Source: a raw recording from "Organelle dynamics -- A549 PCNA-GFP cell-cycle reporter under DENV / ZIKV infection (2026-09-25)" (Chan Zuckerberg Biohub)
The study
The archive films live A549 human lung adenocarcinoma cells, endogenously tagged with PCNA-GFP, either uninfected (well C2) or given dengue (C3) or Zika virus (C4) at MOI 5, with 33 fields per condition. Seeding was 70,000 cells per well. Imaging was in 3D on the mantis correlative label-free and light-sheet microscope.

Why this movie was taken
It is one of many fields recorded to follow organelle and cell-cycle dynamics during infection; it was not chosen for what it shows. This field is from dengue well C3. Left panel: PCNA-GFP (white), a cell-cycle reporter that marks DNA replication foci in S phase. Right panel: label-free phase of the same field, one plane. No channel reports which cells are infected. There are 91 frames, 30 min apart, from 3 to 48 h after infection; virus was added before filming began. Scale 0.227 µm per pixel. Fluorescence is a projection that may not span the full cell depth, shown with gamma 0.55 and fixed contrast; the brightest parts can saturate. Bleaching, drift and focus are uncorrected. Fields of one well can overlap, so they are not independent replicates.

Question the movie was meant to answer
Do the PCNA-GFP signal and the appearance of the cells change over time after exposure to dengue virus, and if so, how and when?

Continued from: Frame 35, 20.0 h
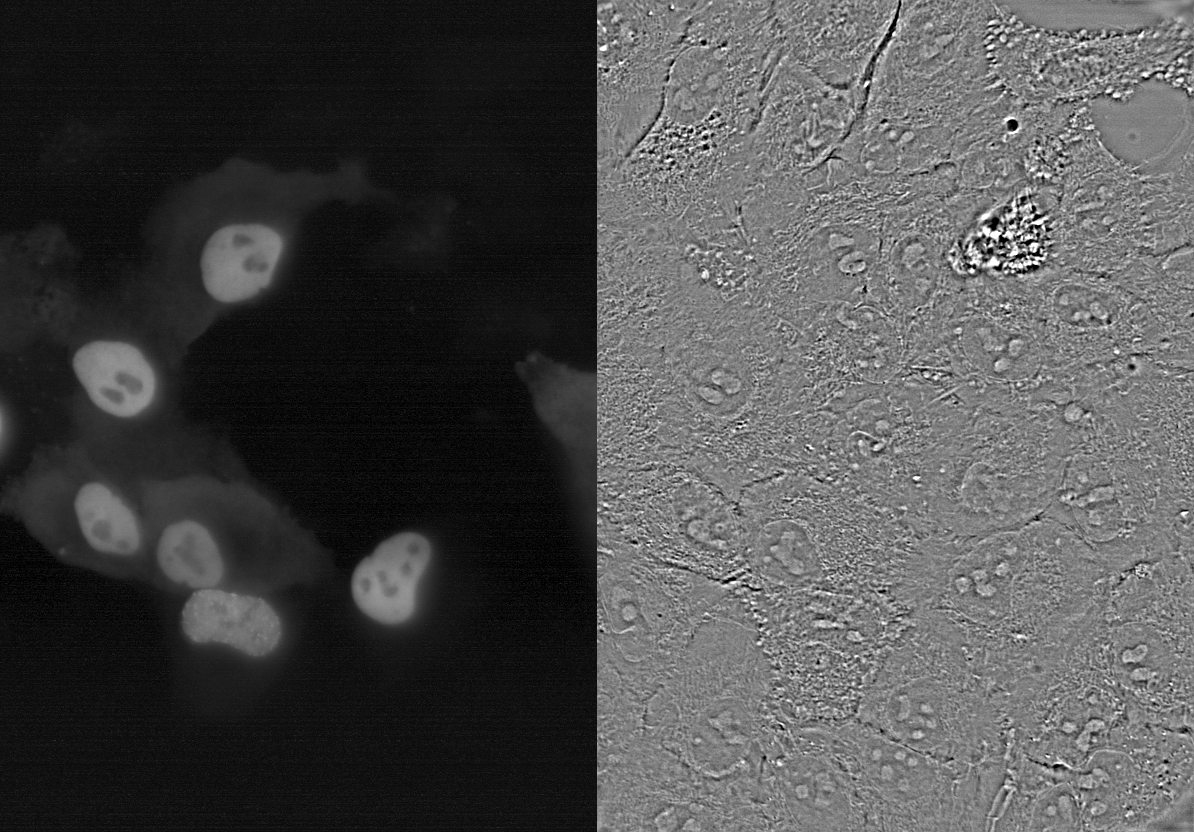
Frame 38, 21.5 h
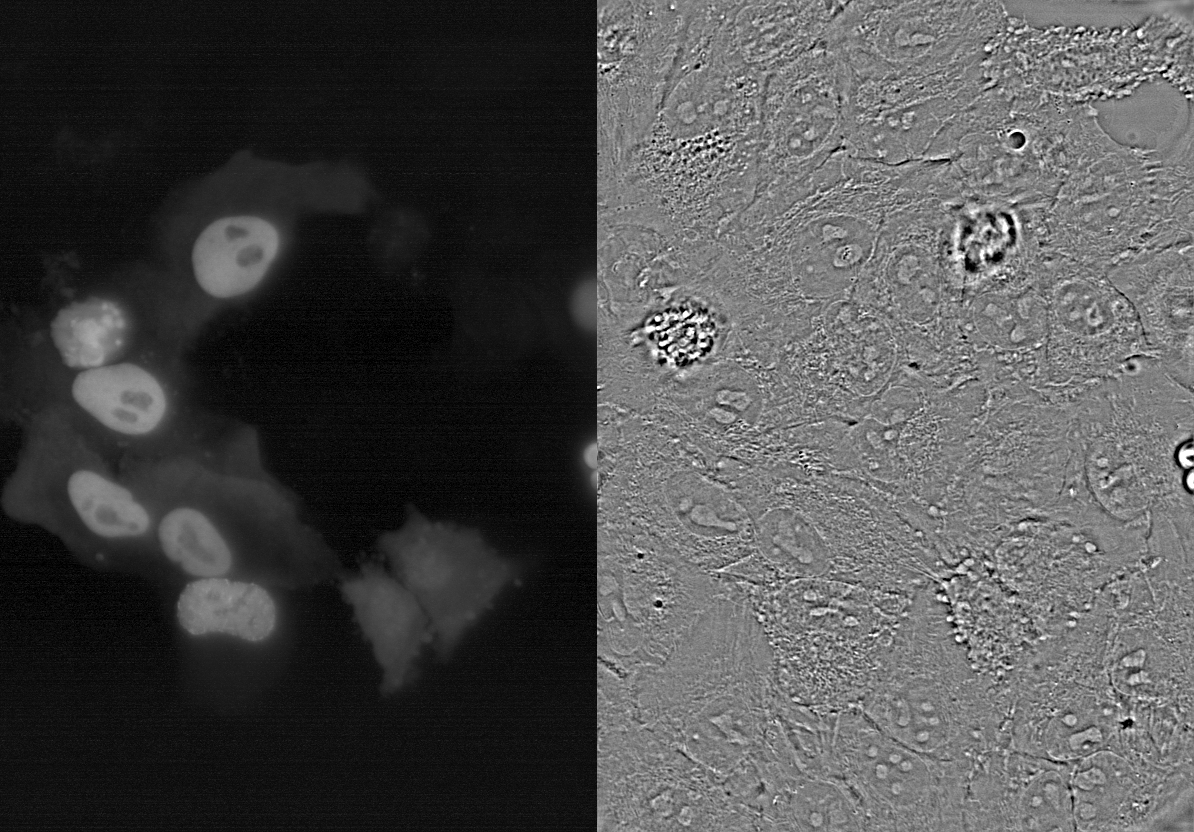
The right-hand cell finishes its cycle. Its clamp stays smooth and nuclear through 20.5 h. By 21 h the cell is round and held by retraction fibres, with PCNA spread through it and a dark bar that is probably a metaphase plate. By 21.5 h two daughters, still with blebbed margins, are spreading, with most PCNA still cytoplasmic. G2 lasted about 2–2.5 h, so this cell met neither a G2 block nor failed division.

Its neighbour still has fine specks, concentrated at the nuclear rim, over otherwise smooth PCNA, so a few clamps are slow to unload or a little DNA is still unfinished. The four older daughters remain without foci in G1, about 7 h after division.

The compact cell beside the gap shrinks further without dividing, which strengthens the case for death. A spread neighbour of the upper daughters also collapses: holes that exclude its dim PCNA mottle its cytoplasm from about 20 h, and by 21.5 h a compact, granular body with bright, clumped PCNA lies there, unlike ordinary replication foci. Vacuolation followed by contraction fits a dying cell better than one that drifted in, though drift is not excluded. Refractile bodies also appear at the right edge. None of these can be tied to dengue.

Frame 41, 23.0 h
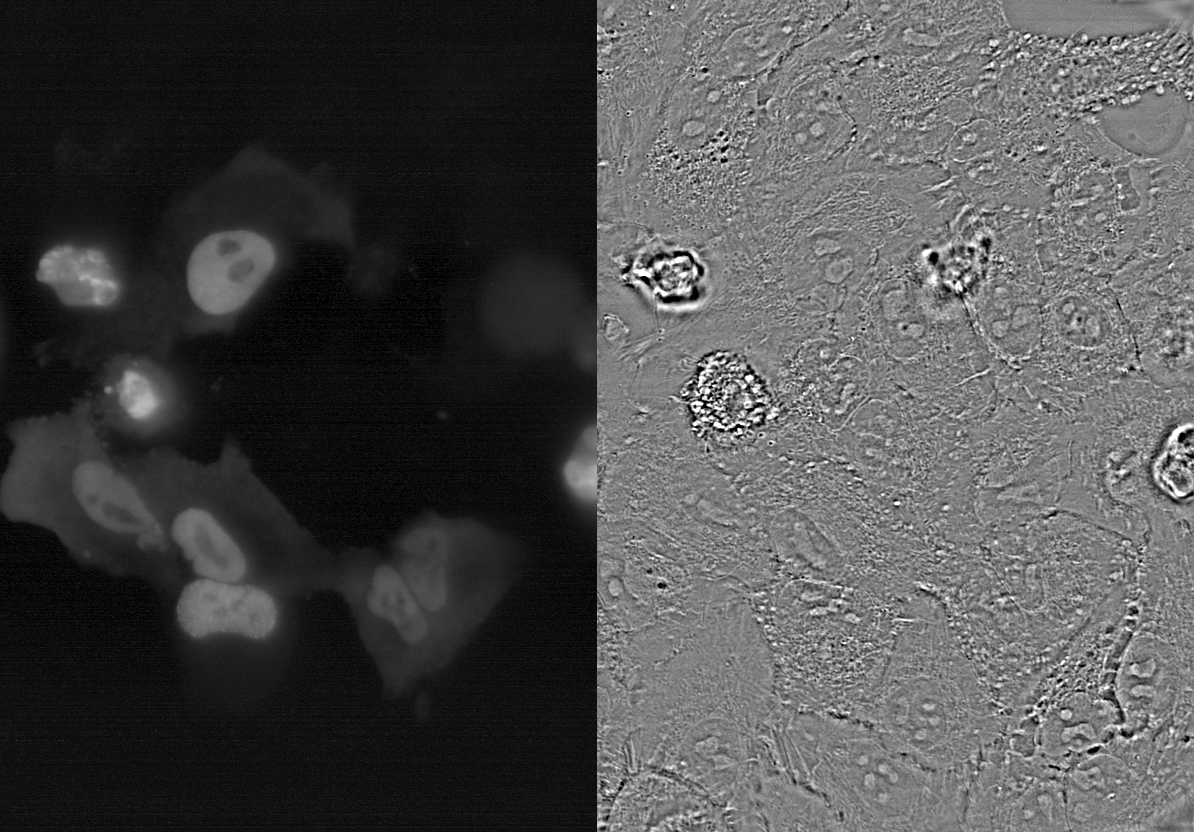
One of the upper G1 daughters collapses, probably by apoptosis, about 8 h after its division. Its nucleus is smooth with clear nucleolar gaps at 22 h, but by 22.5 h it is shrunken and angular while the cell turns granular and retracts. By 23 h the cell is round around a small, very bright nuclear remnant. Mitosis would spread PCNA through the cell, whereas here it stays concentrated in a condensing nucleus, which favours pyknosis. The clumped cell beside it blebs at 22 h and becomes refractile, so it too is probably dying. The compact cell beside the gap becomes more ragged.

In the lower pair, the left daughter's nucleus forms a tapered tail with small blebs by 22.5 h, then dims as its cytoplasm brightens, suggesting the clamp leaks through a damaged envelope. The newest daughters rebuild nuclei with nucleolar gaps by 23 h. The neighbour's rim specks persist, more faintly. Death is now clearer, but dengue, light stress and ordinary loss remain possible causes.

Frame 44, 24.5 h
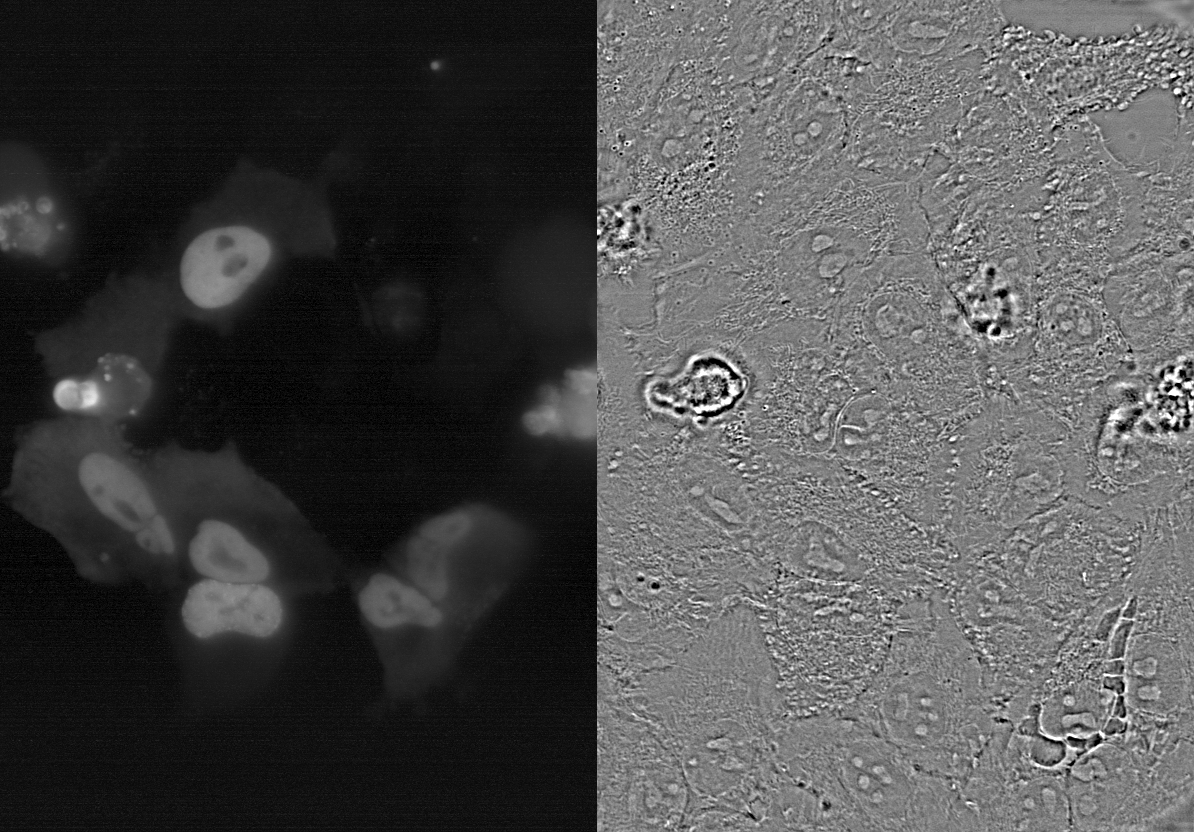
The collapsed G1 daughter progresses through a death that looks apoptotic. Its condensed nucleus rounds up by 23.5 h, shifts to the cell margin by 24 h, and by 24.5 h forms two very bright lobes in a bulge, probably nuclear fragmentation and budding. Its surviving sister remains smooth and in G1 and spreads toward it. The clumped cell breaks into PCNA-bright vesicles as its refractile outline gives way to loose granules by 24 h, perhaps because its membrane is failing. A PCNA-bright cell at the right edge also blebs and becomes granular.

By contrast, the lower left daughter regains nuclear PCNA contrast over its cytoplasm while its tail becomes a distinct lobe. If its envelope leaked, it has probably resealed, so this looks more like survivable damage than the start of death.

The newest daughters keep importing PCNA. In the upper one a rounded, PCNA-poor zone is now clear beside the nucleus, faint since about 22 h, and the nucleus starts to bend around it. Flaviviruses gather ER into large perinuclear replication compartments in other cells, rising from about 16 h after infection (PMC10754076); this zone could be one, but it is unlabelled. No nucleus clearly starts S phase, and death remains scattered in an otherwise attached sheet.

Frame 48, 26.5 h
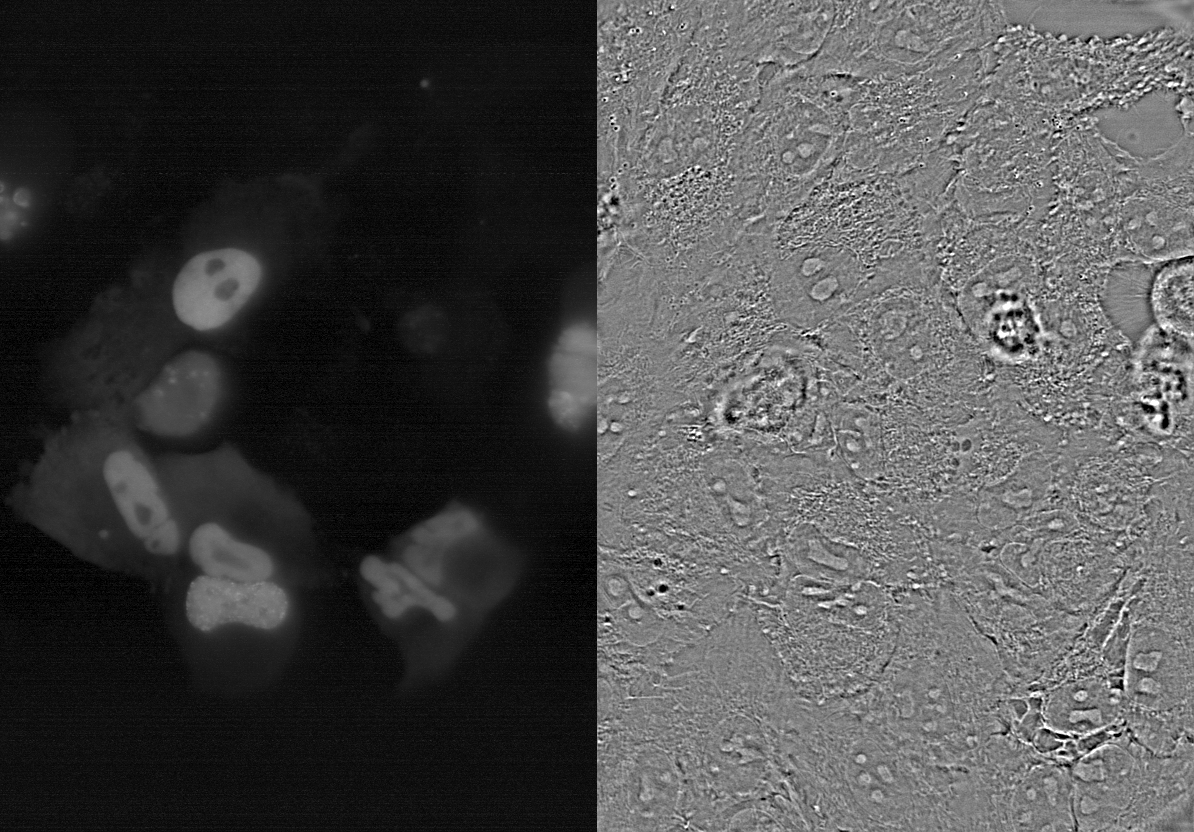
The collapsed G1 daughter appears to pass from apoptosis-like condensation to membrane failure. Its bright nuclear lobes persist at 25 h, then disappear by 25.5 h, leaving weaker PCNA signal throughout a rounded body with a few bright vesicles. As its refractile outline also fades, the nuclear remnant has probably ruptured and protein may be leaking out, consistent with secondary necrosis.

The long-replicating cell, still undivided, shows faint rim specks through 26 h, but many distinct nuclear puncta at 26.5 h. Renewed PCNA loading for repair or abnormal re-replication is possible, as is lingering late S or a focus change. The surviving older daughters stay smooth, about 12 h after division and still in G1. One of the newest daughters develops a deeply lobed nucleus without foci, perhaps under cytoskeletal strain.

At the right edge, a cell rounds at 25.5 h and forms two blebbed bodies by 26 h, probably dividing; another is round at 26.5 h. Death and division thus coexist, without a clear link to dengue.

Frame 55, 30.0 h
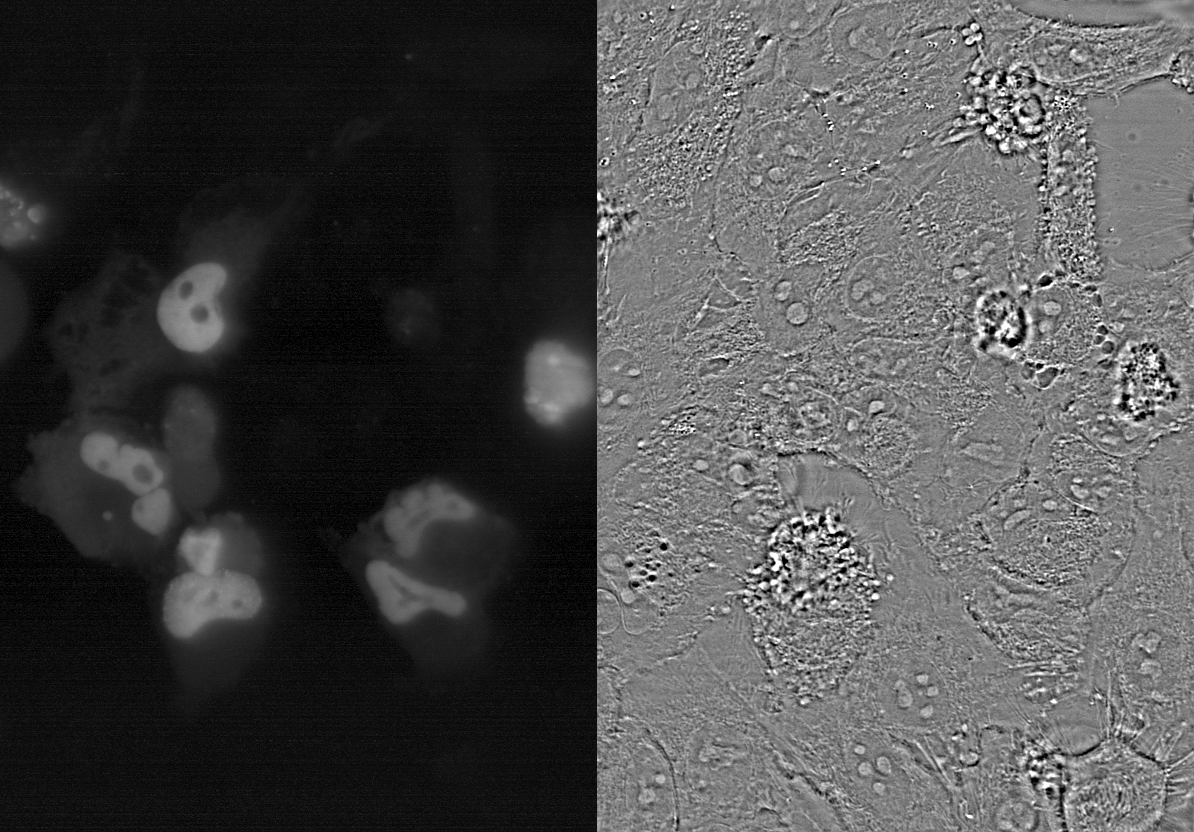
A second G1 daughter dies, this time the right-hand cell of the lower pair, about 15 h after its division. Its nucleus is smooth through 29.5 h; by 30 h it is small, angular and bright, and the cell has contracted into a granular, blebbed mass, baring substrate crossed by retraction fibres. PCNA stays concentrated in the nucleus, so apoptosis-like collapse fits better than mitosis.

The long-replicating cell's puncta peak near 27 h and are largely gone by 29 h, leaving smooth PCNA with nucleolar gaps: whatever reloaded the clamp was transient, and the cell may now be in G2. The other lower daughter's nucleus divides into distinct lobes. The newest pair stays lobed, the upper nucleus now a crescent around its PCNA-poor zone, none with clear foci.

Vacuoles swell in several cells around 27–28 h and exclude PCNA from the surviving upper daughter's cytoplasm. They then recede by phase, perhaps reflecting ER or endosomal stress; dengue is possible but unproven. New granular bodies beside the gaps suggest further death. Yet a PCNA-poor neighbour rounds smoothly on retraction fibres at 27.5 h and is flat by 28 h, probably after dividing.

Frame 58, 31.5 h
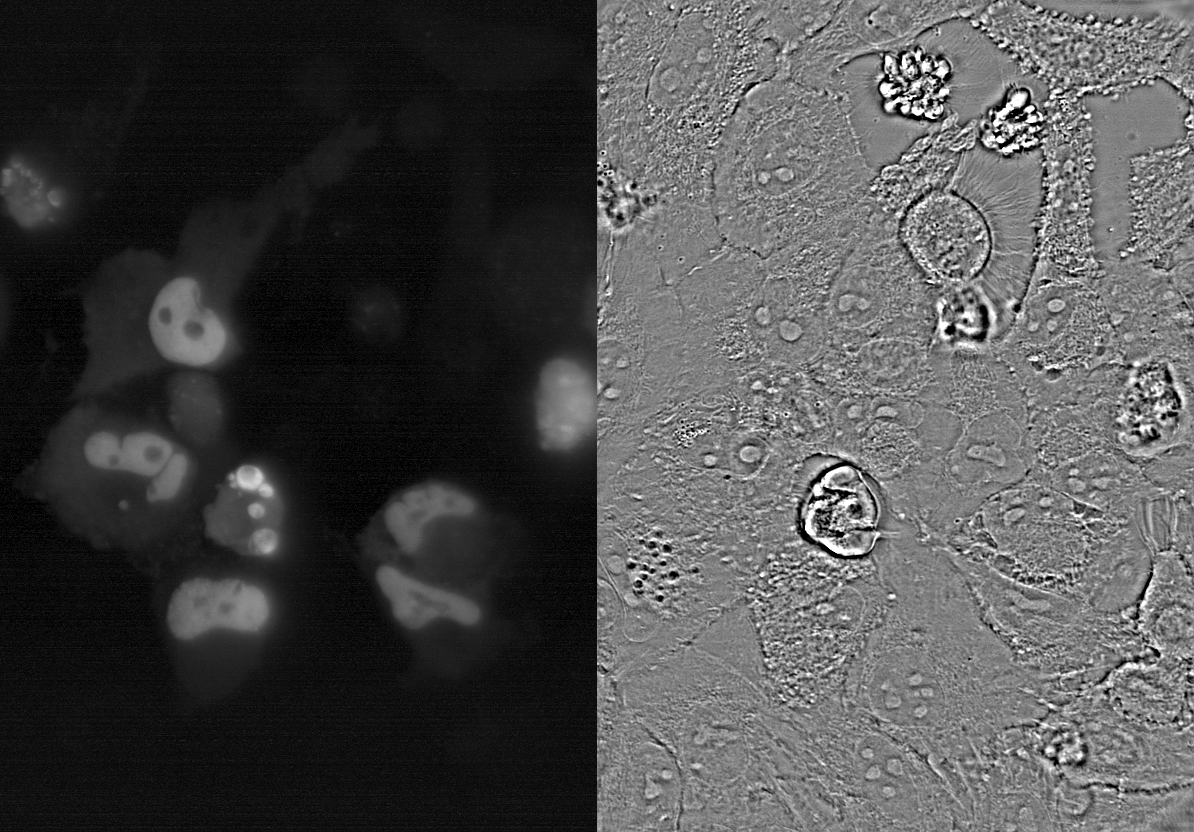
The second dying G1 daughter breaks up its nucleus in a form typical of apoptosis. Its shrunken, angular nucleus at 30 h has split by 30.5 h into several bright PCNA-filled spheres, most of them pushed into surface blebs. They persist to 31.5 h while the cell gains a smooth, highly refractile outline. This body has probably rounded up or begun to swell, but its retained PCNA suggests that it has not ruptured like the first daughter.

Near the upper gap, two PCNA-poor bodies, joined by a beaded strand at 30.5 h, separate and shrink into bleb clusters, baring substrate. These are probably two dying cells, or one torn apart. Below them, a cell rounds smoothly at 31.5 h on long retraction fibres, probably entering mitosis, and a possible division occurs at the right edge.

The upper surviving daughter's cytoplasm again fills evenly with PCNA, so its large vacuoles have receded for now, though the underlying stress may remain. The surviving nuclei show no clear S-phase foci. Death is accumulating, but dengue remains unproven as its cause.

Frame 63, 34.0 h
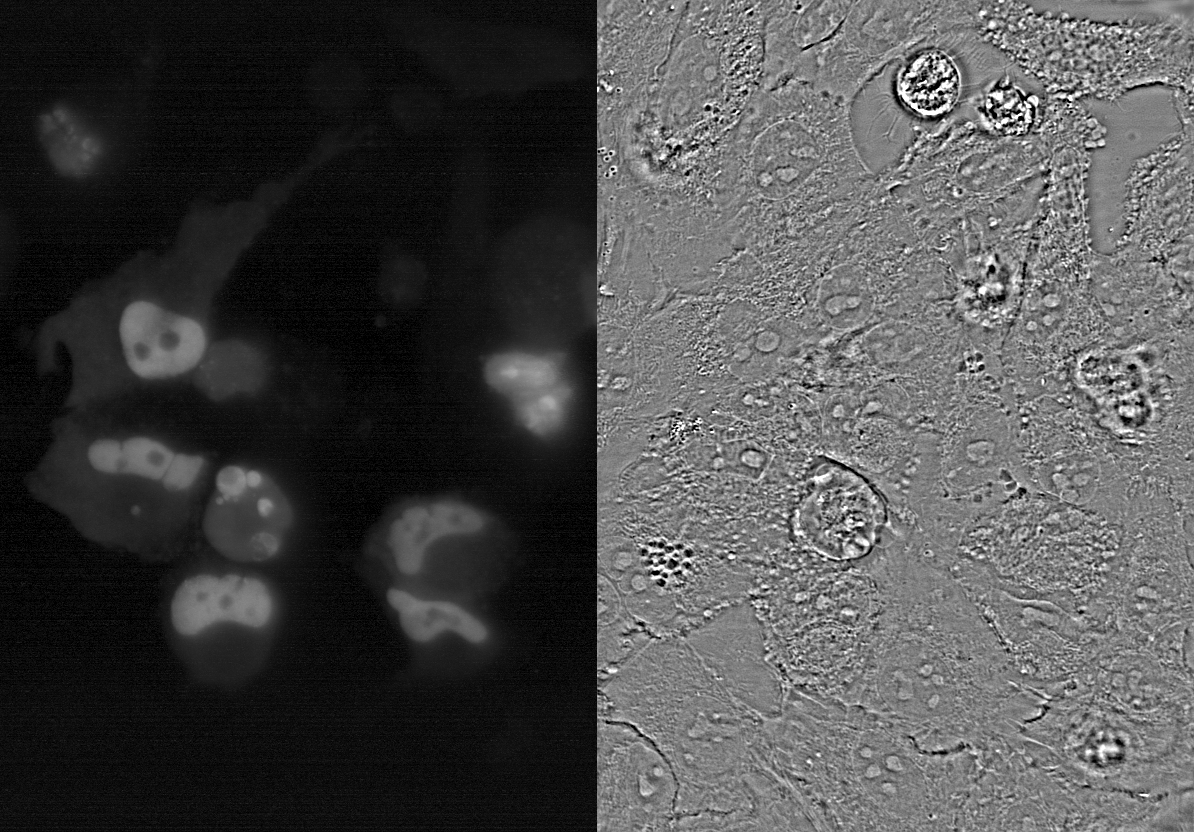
The surviving PCNA-bright cells stay out of S phase, while a neighbour still divides. The upper daughter remains smooth about 19.5 h after division and the newest pair about 12.5 h, so G1 is long or these cells have left the cycle. The long-replicating cell has held smooth PCNA for about 5 h without mitosis, longer than the earlier G2 phases. Its nucleus, concave on one side for hours, still faces a rounded cytoplasmic zone. The newest pair's upper nucleus keeps its crescent around a PCNA-poor zone now more than 10 h old, so this is a lasting structure rather than a passing vacuole. Perinuclear membrane build-up, known in flavivirus infection (PMC10754076), could bend nuclei this way, but so could crowding or cytoskeletal pull, and lobed nuclei also occur in uninfected fields.

The cell rounded at 31.5 h pinches in two at 32 h and flattens over bared substrate by 33 h, confirming mitosis.

The second dying daughter swells and loses refractility from 33 h. Its nuclear spheres dim as PCNA fills the body, suggesting leaking fragments and early secondary necrosis. In the upper gap, the left bleb cluster merges into a smooth, refractile sphere, as that daughter did earlier. Dengue remains unproven as the cause.

